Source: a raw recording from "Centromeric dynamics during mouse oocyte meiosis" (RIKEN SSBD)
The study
A collection of confocal time-lapses of mouse oocytes in meiosis, on SUMO, PIAS ligases (SUMO E3 ligases), Sgo2 and PP2A at centromeres, and on centromeric cohesion.

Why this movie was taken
It is one of several recordings of oocytes expressing mNeonGreen-PIAS(dn)-Rec8f-CENP-C, dominant-negative PIAS tethered to kinetochores through what is, by its name, a cleavable Rec8 fragment. A matching set uses a non-cleavable fragment, Rec8f(nc). It was not chosen for what it shows and may be uneventful. Left: fluorescence, green is mNeonGreen on the fusion, magenta is H2B-mCherry (chromosomes); maximum projection of 10 planes 2.6 µm apart, so depth is lost and small objects between planes can be missed. Right: transmitted light, middle plane only. Field 30 µm, 0.119 µm per pixel. 145 frames about 5.58 min apart, 0 to 803.1 min; 16 are missing and black. The stage at the first frame is not recorded. Whole-field jumps are probably microscope re-centring. Images are smoothed, gamma 0.8, with one fixed contrast per channel, so a weak channel can show mostly background; bleaching is uncorrected.

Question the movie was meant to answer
Where is the tethered fusion over time, and how do the chromosomes behave in an oocyte expressing it?

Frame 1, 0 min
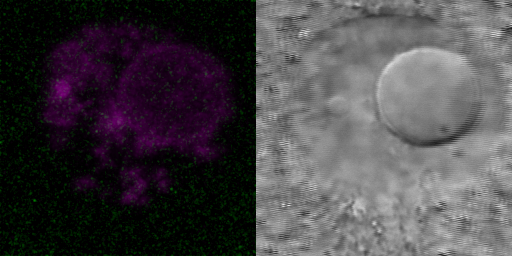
This is a mouse oocyte, still arrested in meiotic prophase I. Its germinal vesicle is intact: transmitted light shows a smooth nuclear area containing one large, sharply bounded nucleolus about 12 µm across, surrounded by granular cytoplasm. H2B-mCherry marks decondensed chromatin as faint, diffuse patches, some along the nucleolar border, with two brighter clumps that are probably clustered pericentromeric heterochromatin. No individual bivalents are resolved.

Normally, Cdk1 activation breaks down the nuclear envelope, the bivalents condense, and a spindle gathers and aligns them over several hours. At anaphase I, separase cleaves Rec8 cohesin along the arms, while Sgo2-PP2A keeps centromeric Rec8 dephosphorylated and uncut, holding sister chromatids together until meiosis II.

The experiment asks what SUMO ligation by PIAS does at centromeres. CENP-C should carry dominant-negative PIAS to kinetochores, and the Rec8 fragment is presumably a separase site that could release it at anaphase, provided local protection allows cutting.

The fusion forms no centromeric foci yet. Its mNeonGreen signal is close to detector noise, but the cytoplasm averages about 1.6 times the nucleus, so a dilute cytoplasmic pool probably exists already. Low expression, exclusion from the nucleus or both could keep it off centromeres.

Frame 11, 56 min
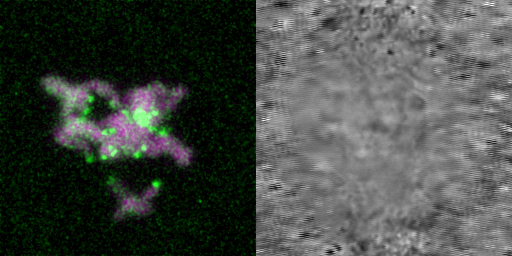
The oocyte has resumed meiosis: germinal vesicle breakdown occurred between 28 and 39 min. At 28 min the nucleolus was still about 12 µm across with chromatin draped around it; by 33 min it had shrunk to about 8 µm and faded, and by 39 min it was gone and H2B-mCherry had gathered into dense, knotted chromatin. Cdk1 activation presumably drove this. By 56 min bivalent arms project from the mass and one body, probably a bivalent, lies apart, but there is no aligned plate yet.

The fusion first appears on this chromatin at 39 min as small foci, then brightens into many spots and one large cluster. The outlying body is V-shaped, with a bright spot at one arm tip and a fainter one at the other, fitting the near-terminal mouse centromere, so the foci are probably kinetochores recruited through CENP-C. A weaker signal also rises along the chromosomes, perhaps PIAS binding chromatin.

The cytoplasmic fusion signal roughly doubled by 22 min while the nucleus stayed dimmer, and nuclear signal rose only from 33 min. The fusion was therefore probably kept out until envelope breakdown, with continued synthesis adding to the pool.

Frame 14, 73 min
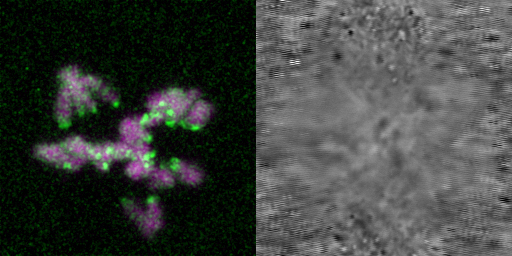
The oocyte is in early prometaphase I, and its knotted chromatin is separating into individual bivalents. The main group has spread from about 17 to 21 µm across, with gaps opening and one cluster parting from the rest. The large fusion cluster split in two by 61 min, became short strings by 67 min, and is now mostly separate foci. It was therefore probably a cluster of centromeres, perhaps inherited from the chromocentres, rather than an aggregate.

The outlying bivalent showed an equally bright focus on each of its two tips at 61 min, presumably its homologous centromeres. Both tips point toward the main group: this bivalent is not visibly bi-oriented. Elsewhere, many foci line the gaps while arms extend outward. In other mouse oocytes, early microtubules push bivalents onto the surface of a microtubule ball, with arms outward; that may be happening here, but microtubules are unlabelled. The tethered PIAS(dn) has not blocked this dispersal, and a weaker arm signal persists.

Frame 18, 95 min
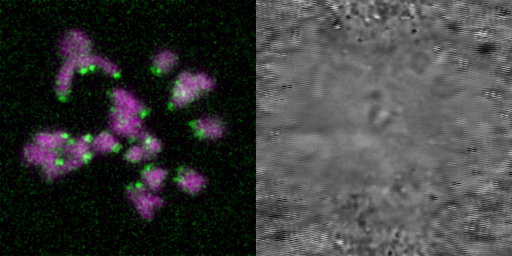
The oocyte is still in prometaphase I, and its bivalents are resolving further as they move outward. The group to one side of the central mass lost contact with it by 84 min, then broke into at least three bodies by 95 min; the set now spans about 24 µm, up from 21 µm. Small bodies also parted from the central mass, although some clusters remain unresolved.

In the peripheral bivalents, fusion foci face the centre while arms point outward. This strengthens the microtubule-ball interpretation: kinetochores probably engage its surface as growing microtubules push the chromosomes apart. The central mass, with foci on opposite edges, may lie above or below such a ball, but projection hides this. The bivalent that lay apart earlier was joined by its spreading neighbours by 84 min and now sits on the rim with them. On the far side, the cluster that parted first has become V-shaped, with about four foci, two at its arm tips and two in its notch. It is therefore probably at least two bivalents, with all visible kinetochores facing inward. No plate has formed.

The fusion's arm signal has weakened relative to H2B-mCherry on many chromosomes while kinetochore foci persist. Compaction concentrating H2B, loss of arm-bound fusion or bleaching could explain this.

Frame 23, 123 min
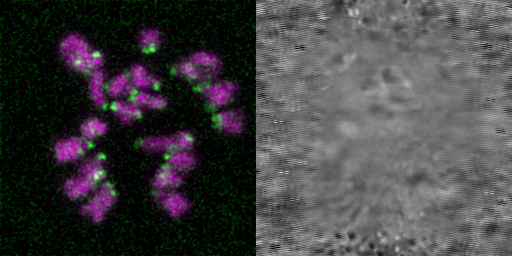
The oocyte remains in prometaphase I, and dispersal is giving way to rearrangement: the whole set still spans about 23 µm, but its clusters resolve into individual bivalents. The clump at one side split into rod-like bodies by 100 min. The central mass parted from its neighbours by 106 min, moved off-centre and loosened into several bodies by 117-123 min. A chromatin-poor middle now lies inside a loose ring, with most peripheral fusion foci still facing inward. In other mouse oocytes, bivalents form such a prometaphase belt on the spindle surface as microtubules are sorted [PMC12457643], so microtubules are probably arranging them here.

One body beside this gap lengthened from about 4-5 to 6-7 µm between 100 and 123 min, with fusion foci at opposite ends. Opposing kinetochore pulls could be stretching a bivalent, although tilting into the imaging plane would look similar. The V-shaped body came apart into a rounded body and slender rod-like pieces by 117 min, as expected if it held more than one bivalent. Kinetochore-bound PIAS(dn) persists without blocking resolution; no plate has formed.

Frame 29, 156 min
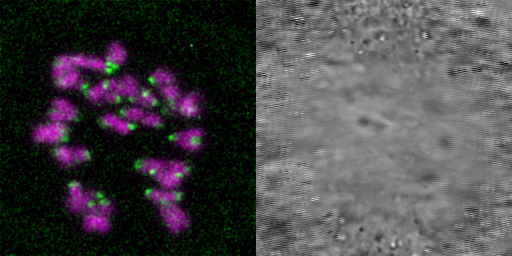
The oocyte remains in prometaphase I, and most of its bivalents keep the loose ring while shifting around it. The chromosome-poor middle opened widest around 139-145 min; the set then narrowed from about 22 to 20 µm across, but no plate has formed.

Kinetochores now give better evidence of pulling. In one bivalent beside the gap, the fusion focus stood out on a thin chromatin neck from 139 to 151 min, probably drawn inward by microtubules, then partly recoiled by 156 min. The lengthened body has stayed about 6 µm long, favouring sustained stretch over brief tilting, although neighbours overlap it.

Orientation is mixed. Two rods near the gap lie roughly parallel, with foci at opposite ends, suggesting bi-orientation along a shared axis, whereas another bivalent held both foci side by side facing inward at 151 min. One rod also appears in the middle transmitted plane, so my suggestion that this group lay above or below the ball is weaker. PIAS(dn) stays at kinetochores.

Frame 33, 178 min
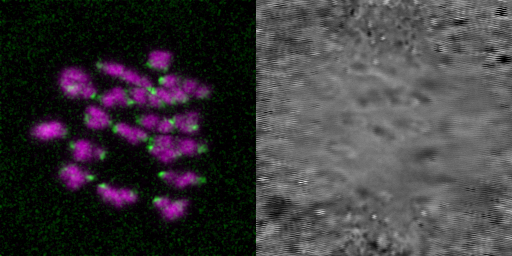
The oocyte is still in prometaphase I, but more of its bivalents are now taking up a shared orientation, which suggests the microtubule ball is becoming a bipolar spindle. By 178 min many rods lie roughly parallel, several with fusion foci at opposite ends, strengthening the bi-orientation reading from two rods at 156 min. The chromosome set narrowed across this axis from about 23 to 20 µm but still spans about 21 µm along it, so there is no plate.

Some bivalents probably reoriented. In one at the ring's edge, both foci faced inward at 162 min; it lay along the common axis by 167 min. Two bivalents on one flank have a fusion focus drawn inward, on thin chromatin or ahead of the main body, consistent with kinetochore pulling. Another beside them has become isolated, its weak visible focus facing the group, so congression is uneven. PIAS(dn) remains at kinetochores without visibly preventing this ordering.

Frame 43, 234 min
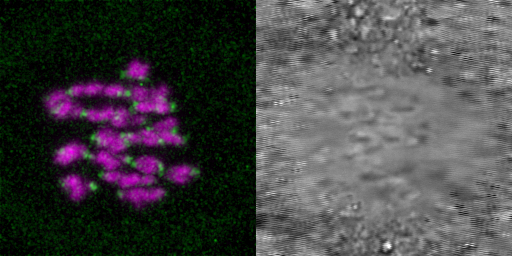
The oocyte is in mid to late prometaphase I, and its bivalents are congressing from the loose ring toward the middle of what is probably a bipolar spindle. The chromosome-poor gap filled by 195-206 min, and many rods now stack in parallel, several with fusion foci at opposite ends. The set narrowed across the shared axis from about 20 to 17 µm, mostly by 206 min. Along the axis it fluctuated between about 17 and 21 µm and is now 18 µm, so there is still no plate.

The isolated bivalent moved roughly 4 µm toward the group between 195 and 206 min, its fusion focus leading. Its kinetochore therefore probably gained microtubule-based transport or pulling, though the motor cannot be identified. Several flank bivalents still show one focus facing inward, with arms behind, so bi-orientation remains incomplete.

PIAS(dn) stays at kinetochores, as expected before separase activation. About 195 min after envelope breakdown, incomplete alignment is not clear evidence of a defect.

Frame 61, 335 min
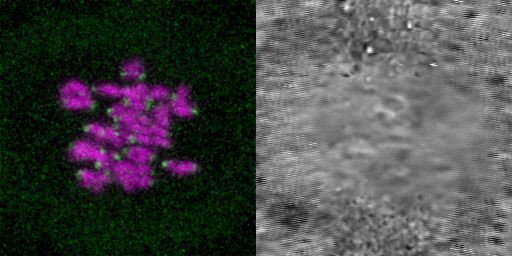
The oocyte is still in prometaphase I, with most bivalents packing more tightly around the middle of the probable spindle while a few stay outside. The set shrank modestly, from about 18 to 16.5 µm along the shared axis and 17 to 16 µm across it, so there is no complete plate.

Two flank bivalents congressed. One met the group by 268 min; the other had fusion foci at opposite ends at 268-301 min and reached it by 318 min, suggesting that it bi-oriented before moving in. A small bivalent stays at the spindle's rim with its arms bulging outward. Its two foci both lie on the side facing the group, but since at least 257 min they have been spaced about 2 µm apart along the spindle axis, so it is probably bi-oriented there. In other mouse oocytes, bivalents in this outer region stretch later than inner ones [PMC12457643]. A larger, ring-like bivalent toward one pole shows no clear pair of foci, so its orientation is unresolved. On the opposite flank, a rod now shows foci at both ends but remains off-centre.

PIAS(dn) persists at kinetochores, though its foci look weaker as diffuse cytoplasmic signal rises, perhaps from continued synthesis. Chromosomes have not separated, so separase release is unlikely. About five hours after envelope breakdown, these stragglers could be delayed or within normal variation.

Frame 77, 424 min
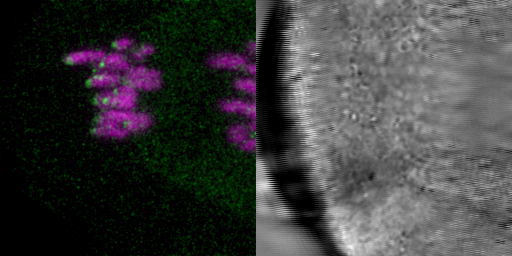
The oocyte has entered anaphase I: between 418 and 424 min its bivalents came apart into two chromosome groups about 6 µm apart, the farther one partly outside the field. APC/C activation and separase cleavage of arm Rec8 probably allowed this, about six and a half hours after envelope breakdown. PIAS(dn) therefore did not block homologue separation, and no chromatin bridge is visible.

Beforehand, congression was nearly completed. The off-centre rod joined by 379 min, and by 402 min the rim bivalent and the ring-like one had both been drawn into a compact set about 13 µm along the axis and 14 µm across. The rim bivalent had kept two foci spaced along the spindle axis until 396 min, so it was probably bi-oriented. At 418 min the set was still one mass but had lengthened to about 16 µm along the axis, probably the start of separation, although tilt could contribute.

In the visible group, fusion foci lead toward the pole and arms trail, as expected if kinetochores are pulled poleward. This group lies a few micrometres from the oocyte surface, suggesting polar-body extrusion there; re-centring obscures any spindle migration. Persisting foci show that the fusion was not fully released; Sgo2-PP2A protection or incomplete cleavage could explain this.

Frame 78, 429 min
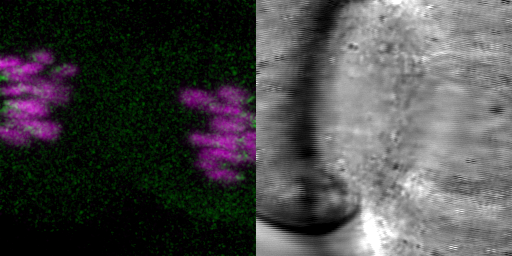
The oocyte is in mid to late anaphase I. Its two chromosome groups are moving apart quickly, and the clear gap between them has about doubled in one interval, from roughly 6 to 12-13 µm, or just over 1 µm per minute. Re-centring shifted the whole field but cannot widen this gap. Kinetochore pulling and spindle elongation probably both contribute; without visible poles they cannot be separated. No chromatin lags or bridges between the groups, so the homologues appear cleanly disjoined despite the tethered PIAS(dn).

The second group is now better seen, and its fusion foci also lie on the poleward side with arms trailing, extending the kinetochore-led reading to both groups. Foci are fainter and smeared, but H2B-mCherry is also less sharp, probably from motion or focus, so this is not evidence of separase release.

Transmitted light now shows a rounded lobe at the surface near the cortical group, probably an early polar-body bulge, although a changed view could contribute.

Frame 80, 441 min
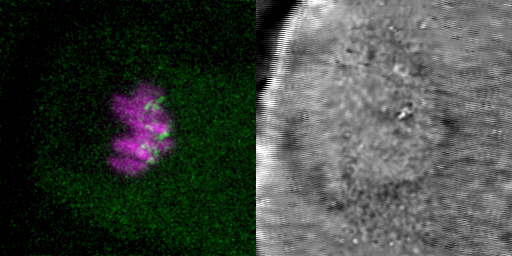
The oocyte is finishing anaphase I and dividing unequally, extruding one chromosome group into the first polar body. By 435 min the gap between the groups had grown from 12-13 to roughly 17-19 µm, still about 1 µm per minute. A sharp cleft crossed between them in transmitted light, with one group inside the rounded lobe and the other in the oocyte. This confirms the lobe as the forming polar body. The cleft probably reflects actomyosin ring constriction guided by the central spindle, both unlabelled; whether abscission is complete cannot be seen.

By 441 min the view has re-centred on what is most likely the oocyte-retained group, and the polar-body set is out of field. Its arms are packing into a mass about 11 by 7 µm, pointing toward the nearby surface, while distinct fusion foci line its inward, poleward face. Their sharpness supports motion or focus as the cause of the blur at 429 min. At least part of the kinetochore PIAS(dn) has therefore outlasted homologue separation, consistent with protection or incomplete cleavage of its Rec8 fragment.

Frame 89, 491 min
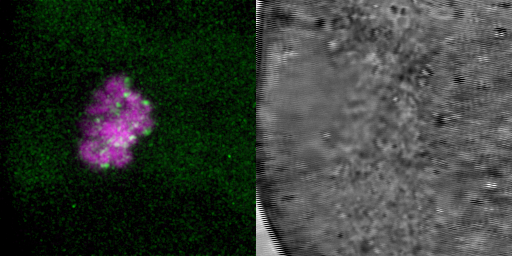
The oocyte is probably leaving telophase I and starting prometaphase II, without any visible return to interphase. The retained chromosomes first packed tighter: by 457 min they formed a crescent about 9.5 by 6 µm, with fusion foci along its convex, poleward face and arms trailing toward the surface. The set then loosened, reaching about 11 by 9 µm by 491 min with a lobed outline, yet its H2B-mCherry stayed condensed.

From 468 min the foci also spread through the mass, some reaching the surface-facing side. Kinetochores thus seem to be losing their shared poleward orientation, probably as anaphase microtubules give way to a new spindle, although rotation of the set in projection could add to this.

Organelles are sparse between the chromosomes and nearby surface, where a smooth zone probably marks the remaining central spindle.

PIAS(dn) stays at kinetochores more than an hour after separation. Its foci brightened after 441 min, but so did H2B-mCherry as the chromosomes packed together, so this need not mean added fusion. Retention could reflect protected or uncut linkers, slow cleavage, or newly bound fusion.

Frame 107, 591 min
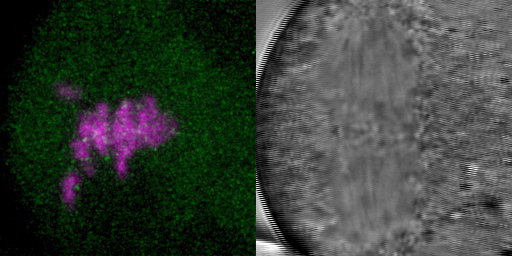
The oocyte has built a bipolar meiosis II spindle, and its dyads are congressing onto it. The loosened mass broke into separate chromosomes spread over about 15 µm by 524 min, then gathered from 558 min into a band 12 µm wide across the spindle. Transmitted light now shows fibres running to both sides of this band, in a spindle roughly 25 µm long, parallel to the cortex, supporting the prometaphase II reading at 491 min. Two bodies remain off the plate on the spindle's cortical flank, one in each half, probably not yet bi-oriented. One carries roughly twice the H2B-mCherry of the other, as a dyad and a single chromatid might, but focus or normal differences in chromosome size could explain it.

The polar body briefly re-entered view around 558 min with its own chromatin, confirming this is the oocyte's set.

Fusion foci weakened between 491 and 541 min, mostly by 524 min, to about a quarter of their contrast before anaphase, and are now barely detectable while the cytoplasmic signal persists. Bleaching alone is thus unlikely. Two companion oocytes with the uncleavable linker also lose contrast at this stage but keep nearer half, so late linker cleavage may contribute, along with CENP-C turnover, chromosome spreading or competition from unbound fusion.

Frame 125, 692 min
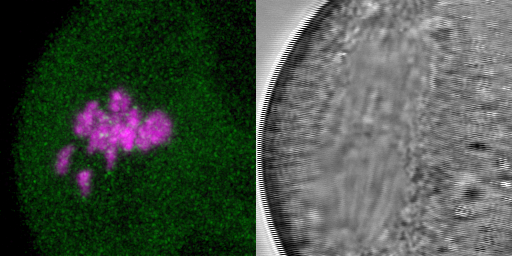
The oocyte keeps its bipolar meiosis II spindle but does not hold a stable metaphase plate: most chromosomes stay in a band about 12 µm wide while a few leave and rejoin it. A rod projecting from the band at 591 min stood apart by 608 min, when another body lay about 13 µm away, near one pole. At 631 min two slender rods of similar size lay side by side off the band, and at 636 min two lay end to end near that pole; by 641 min one reached the band while another body remained at the pole. At 675 min all visible chromosomes were in or touching the band, yet by 692 min two lay separate in the opposite half, on the cortical flank.

Such traffic suggests unstable or one-sided kinetochore attachments. Single chromatids, freed by early loss of centromeric cohesion, would behave this way because they lack a partner for bi-orientation, and matched pairs could be separated sisters. Misattached intact dyads could move like this too, and identity cannot be followed between frames. No anaphase II has begun.

Weak fusion foci persist within the plate, slightly clearer at 641-675 min, so some PIAS(dn) remains at kinetochores.

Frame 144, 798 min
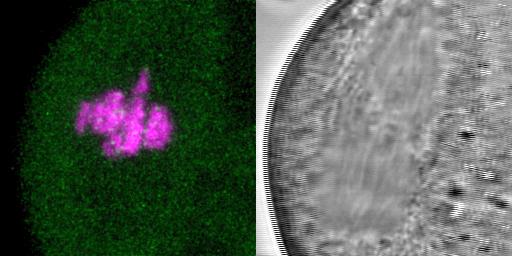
The oocyte is still in meiosis II with a persistent bipolar spindle, but its chromosomes have not settled into a stable plate more than six hours after anaphase I. One of the two outliers had reached the band's cortical edge by 708 min, and at 725 min all visible chromosomes were in or touching it. Two slender rods lay together off the cortical flank at 737 min, and by 742 min one was in each half. At 747 min a rod about 4 µm long lay alone in the half opposite the 692 min outliers, and at 753 min one lay farther toward that pole. At 770-775 min two bodies were near it, well clear of the band, and one was still there at 787 min. By 798 min all visible chromosomes touch the band again, one rod projecting poleward; outliers beyond the field or between planes could be missed.

This rod-like projection sometimes carries a weak fusion focus at its poleward tip, notably at 708 min, suggesting one-sided kinetochore pulling. The slender outliers, often two of similar size, would fit single chromatids, but misattached dyads remain possible. PIAS(dn) persists faintly at some centromeres.

The absence of anaphase II fits the normal egg arrest, in which Emi2 restrains APC/C until fertilisation, so it says nothing about PIAS(dn).

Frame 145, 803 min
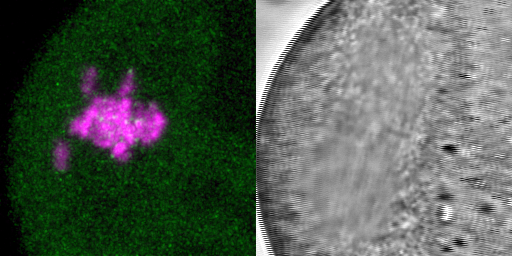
The oocyte ends the recording in meiosis II with its bipolar spindle intact, and its plate is losing chromosomes again. Within one interval two slender bodies about 3.5 µm long appear, one in each spindle half. One lies just off the band beside the persistent rod, and the other lies on the cortical flank, clear of the band by a micrometre or so. Most chromosomes stay in a band about 11 µm wide, so this is not anaphase II.

Escape at roughly 1 µm per minute would fit one-sided kinetochore pulling. The bodies are dim, though, and could have been missed between planes at 798 min, so some may not have just left. Their matching size on opposite sides makes separated sister chromatids tempting, but pairing cannot be traced and misattached dyads remain possible.

PIAS(dn) still gives weak foci in the band and at the rod's poleward tip. This oocyte therefore separated homologues cleanly but never kept a stable meiosis II plate; without controls, the fusion's role is unknown.

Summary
This mouse oocyte resumed meiosis from prophase arrest and completed meiosis I. Its nuclear envelope broke down at 28-39 min, presumably under Cdk1, and the fusion, until then dimmer in the nucleus than in the cytoplasm, appeared at centromeres, probably held by CENP-C. Bivalents dispersed into a loose ring by 123 min, with kinetochores mostly facing inward, probably around a microtubule ball. From about 178 min they took up a common axis as the spindle presumably became bipolar, then congressed unevenly into a compact set by 402 min.

Homologues separated between 418 and 424 min, presumably after separase cut arm Rec8. The groups parted at about 1 µm per minute with kinetochores leading, and one entered the polar body by 435 min. The retained chromosomes stayed condensed, loosened by 491 min and were on a bipolar meiosis II spindle by 591 min. Most remained in a band, but a few repeatedly left and rejoined it until 803 min. No anaphase II occurred, as expected of an unfertilised egg.

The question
The movie answers this partly. The fusion marked kinetochores from 39 min, with a weaker early arm signal, and foci survived anaphase I (424-491 min). They faded to about a quarter of their earlier contrast by 524-541 min and persisted weakly in the meiosis II band to 803 min, while cytoplasmic signal persisted. Chromosome behaviour is clearer: homologues disjoined without visible bridges (424-435 min), but the meiosis II plate was unstable (591-803 min).

The movie does not show whether the Rec8 linker was cut, because the tag's position relative to the cleavage site is not given and new fusion could replace released protein. Nor can it attribute the unstable plate to PIAS(dn). Among companion movies, two oocytes with the uncleavable linker also had chromosomes off the meiosis II plate, whereas one with this cleavable construct kept them together; a ligase-competent PIAS and uninjected oocytes would still be needed.

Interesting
1. Slender chromosomes, some about 3.5-4.5 µm long and often two of similar size, repeatedly left the meiosis II band (591-803 min), lying side by side at 631 min and near one pole at 770-775 min. They could be single chromatids from early loss of centromeric cohesion, or misattached dyads. The traffic is fairly certain, its cause is not. Chromosome spreads with centromere counts, and live kinetochore tracking, would distinguish them.

2. Fusion foci faded mainly between 491 and 524 min, over an hour after homologues separated. Foci in two uncleavable-linker oocytes fell only to nearer half, which favours some cleavage here. In two other cleavable-linker oocytes, however, foci weakened within about 40 min of anaphase, and a third that divided abnormally kept them. I am moderately sure of the timing but unsure of the mechanism: cleavage could lag until protection falls, CENP-C could turn over, or spreading chromosomes could lower contrast. Tagging both sides of the cleavage site and photobleaching foci would separate these.

3. A small bivalent stayed at the spindle's rim from at least 257 to 396 min, outside the main set, yet its two fusion foci lay about 2 µm apart along the spindle axis. It was probably bi-oriented while its arms bulged outward, and it joined the set before anaphase I. Bi-orientation may thus precede full alignment; confidence is moderate because depth is lost. Imaging microtubules and Mad2 at shorter intervals would test this.

